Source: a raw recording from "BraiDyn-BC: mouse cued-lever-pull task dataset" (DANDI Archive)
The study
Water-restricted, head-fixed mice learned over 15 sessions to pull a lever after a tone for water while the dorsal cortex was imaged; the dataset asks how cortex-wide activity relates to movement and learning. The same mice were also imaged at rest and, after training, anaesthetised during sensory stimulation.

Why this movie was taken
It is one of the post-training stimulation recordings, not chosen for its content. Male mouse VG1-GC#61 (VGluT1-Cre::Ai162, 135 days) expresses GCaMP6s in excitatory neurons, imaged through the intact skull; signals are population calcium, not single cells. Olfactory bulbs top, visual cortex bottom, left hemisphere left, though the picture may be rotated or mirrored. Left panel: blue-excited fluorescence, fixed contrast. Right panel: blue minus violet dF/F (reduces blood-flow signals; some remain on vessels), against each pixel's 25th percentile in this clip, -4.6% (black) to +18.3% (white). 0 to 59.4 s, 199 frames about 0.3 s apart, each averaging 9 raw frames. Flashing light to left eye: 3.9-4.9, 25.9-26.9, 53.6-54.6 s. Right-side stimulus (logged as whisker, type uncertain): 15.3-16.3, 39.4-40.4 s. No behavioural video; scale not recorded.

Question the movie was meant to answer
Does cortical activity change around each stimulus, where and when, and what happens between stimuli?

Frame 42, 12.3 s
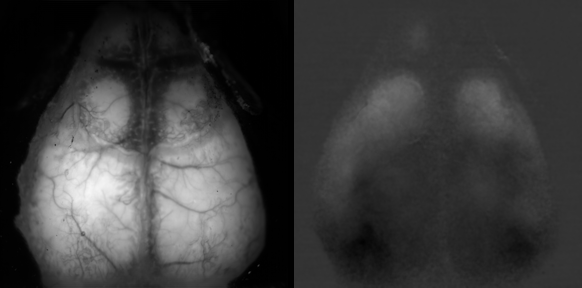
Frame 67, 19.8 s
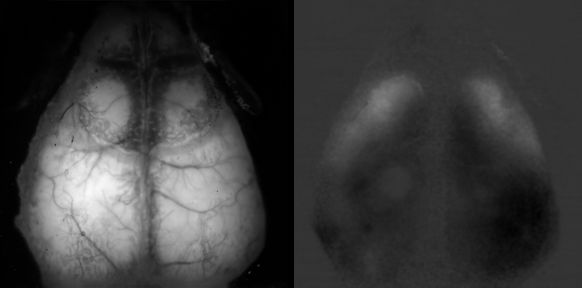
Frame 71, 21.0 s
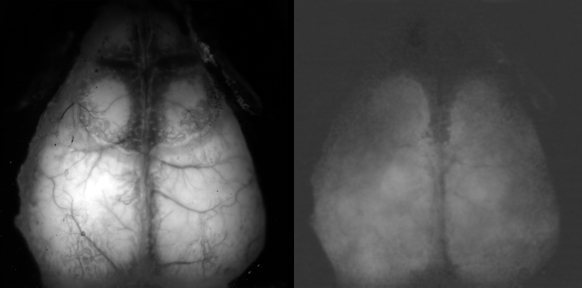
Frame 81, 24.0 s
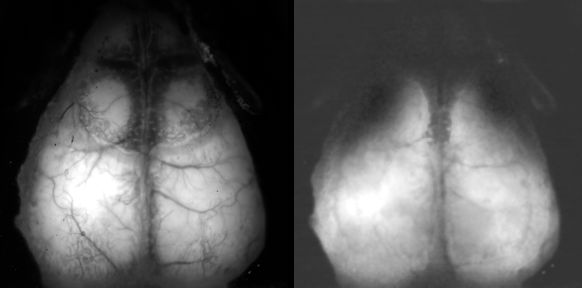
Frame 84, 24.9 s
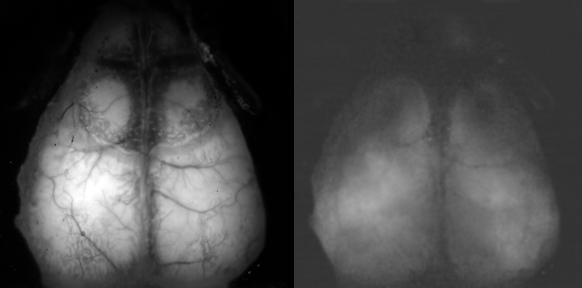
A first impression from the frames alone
The same compact posterolateral spots host both the deepest troughs and the strongest foci, switching within about 1 s. Seen: paired compact zones are the darkest cortex at 11.7-15.0, 33.9-35.4 and 39.0 s, and compact foci of similar size and place are the brightest at 40.5 s and again at 50.7-52.5 s. Between 39.0 and 39.9 s the left zone goes from trough to the display limit. Inference: this tissue is a hyper-excitable node, perhaps with stronger silencing followed by rebound (recovered synapses, thalamic burst firing), rather than a place waves merely pass through. The background predicts broad waves, not a fixed bistable spot.

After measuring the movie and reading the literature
Visual cortex dims, then brightens most, under anaesthesia
In one anaesthetised mouse, two matching spots, probably visual cortex, often turn from the darkest to the brightest part of their side of the brain within about a second, but a deeper dark spell was not followed by a stronger burst.

What could not be tested comes first: the violet channel alone, atlas registration, a second anaesthetised clip of this mouse, and any cellular mechanism. The rebound prediction was tested and came out against.

Under fentanyl-midazolam-medetomidine this mouse's cortex shows 24 broad calcium peaks in 59.4 s. The reader's observation is right. Two paired posterolateral zones, 10-12% of each hemisphere, hold its darkest point in 49 and 39 of 199 frames and its brightest in 75 and 91. In the corrected panel, 9 of 10 dark episodes on the left and 8 of 9 on the right give way to brightest within 1.2 s; in eight other zones the most was 3 of 6. In the blue-only panel, free of the dark cut-off, the counts are lower, 9 of 12 and 6 of 9.

The zones are probably visual cortex. All three left-eye flashes shift activity towards the right zone, though only one does so beyond the random-onset limit alone.

Most of the pattern needs no special mechanism. These zones swing harder than almost all other cortex, and once scaled by their own variability their troughs are ordinary. They also trail the medial cortex, in all four quarters of the clip, by less than one frame: at 39.0 s medial cortex is already up while the spots are low. Surrogates keeping only amplitude and linear delay already switch dark to bright in about half of episodes.

Something local is left over. Neighbours explain 71 and 83% of the variance and the rest is shared between hemispheres (r=0.74). Switching exceeds the surrogates in the corrected panel (p<0.01, 0.02) but not in the blue panel (p=0.07, 0.22). That speaks partly against my reading and keeps a local switch possible. So a fixed, partly independent spot is supported; greater excitability is not shown.

Rebound is not supported. Depth does not predict the next peak in 21 and 22 cycles (rho 0.09, 0.25), duration does not either, and amplitudes are not bimodal. Subtracting the neighbours does not change this. About 20 cycles could miss a modest effect.

Processing could contribute: the floor hides trough depth and may inflate corrected counts, averaging nine raw frames blurs onsets, each pixel has its own baseline, and this is one 59.4 s excerpt. The blue panel argues against the correction as the source.

At this place it repeats in 0 of 5 other movies, including two of the same mouse awake. The nearest work opened, PMC9722264, describes quiet-burst alternation and refractory waves in mouse visual cortex. What is new is a description in one clip.

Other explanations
Silencing followed by rebound at a hyper-excitable node: about 12%. For: dark-to-bright in 9 of 10 and 8 of 9 episodes, absent at this rate in 8 other zones; excess over lag-preserving surrogates in the corrected panel; largest 1.2 s residual upswing 11.9 and 9.5 against surrogate limits 10.9 and 9.1. Against: trough depth does not predict the next peak, rho 0.09 (21 cycles) and 0.25 (22), nor does duration, 0.08 and -0.18; neither does it in the neighbour-subtracted signal, rho 0.21 and -0.09, 19 cycles each, inside surrogate ranges; trough vs rise -0.73 and -0.52, also inside; amplitude not bimodal (0.42, 0.45 against 0.555). With about 20 cycles a modest relation could be missed.
Stimulus-triggered switch as a contributor: about 8%. For: dark spells end near right-side stimuli at 15.3 and 39.4 s, left above right at 39.9 s. Against: the 39 s rise starts earlier, foci at 36.6 and 50.7 s have no stimulus, and left-right changes (-1.45, -5.51) lie within the random-onset range -5.71 to 4.96.
Depression after flashes: deep troughs come about 8-11 s after 2 flashes, and the third is cut off by the clip end: cannot be tested.
Blood flow, drift or display: about 5%. Blue-only traces agree and rise up to 7.4% in 0.3 s, but the violet test cannot be run and the floor inflates the corrected episode count.

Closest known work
Nearest: PMC9722264 (opened, passages). Same: wide-field and local calcium in mouse visual and somatosensory cortex, quiet periods alternating with bursts, waves that can be local, refractory periods. Differs: isoflurane for slow waves, medetomidine for persistent activity; passages read do not describe a fixed paired spot that is both darkest and brightest. Left as new: only that descriptive pattern, in one clip.
PMC5401891 (opened, passages): voltage imaging of slow-wave motifs under barbiturate, visual cortex as source or endpoint, local waves discussed. Differs: phase motifs, not amplitude extremes.
PMC7835516 (opened, passages): rat isoflurane burst suppression with shifting local foci. Differs: foci not fixed.
PMC11116703 (opened, passages): ICA of mouse wide-field calcium finds separate visual components; retrosplenial ones dominate deep anaesthesia.
PMC10831958 (opened, passages): slow-wave pipeline, notes regional differences in oscillation.
PMC7138610 (abstract only): serotonin and gain of ongoing visual-cortex activity.

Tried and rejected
Not supported: trough depth or duration predicting the next peak, the same in the neighbour-subtracted signal, bistability, and trough-peak relation at 12 visual or lateral sites in four other movies (p 0.13-0.67). My first reading, amplitude plus delay alone, was also too strong: lagged neighbours leave 14-25% of variance and corrected-panel switching exceeds lag-preserving surrogates. My first test of ordinary trough depth used floored values; redone on the blue panel it held. A check failed on syntax and was rerun as a check. Not run: violet channel alone, atlas registration, other recordings of this mouse under anaesthesia, laminar recording.

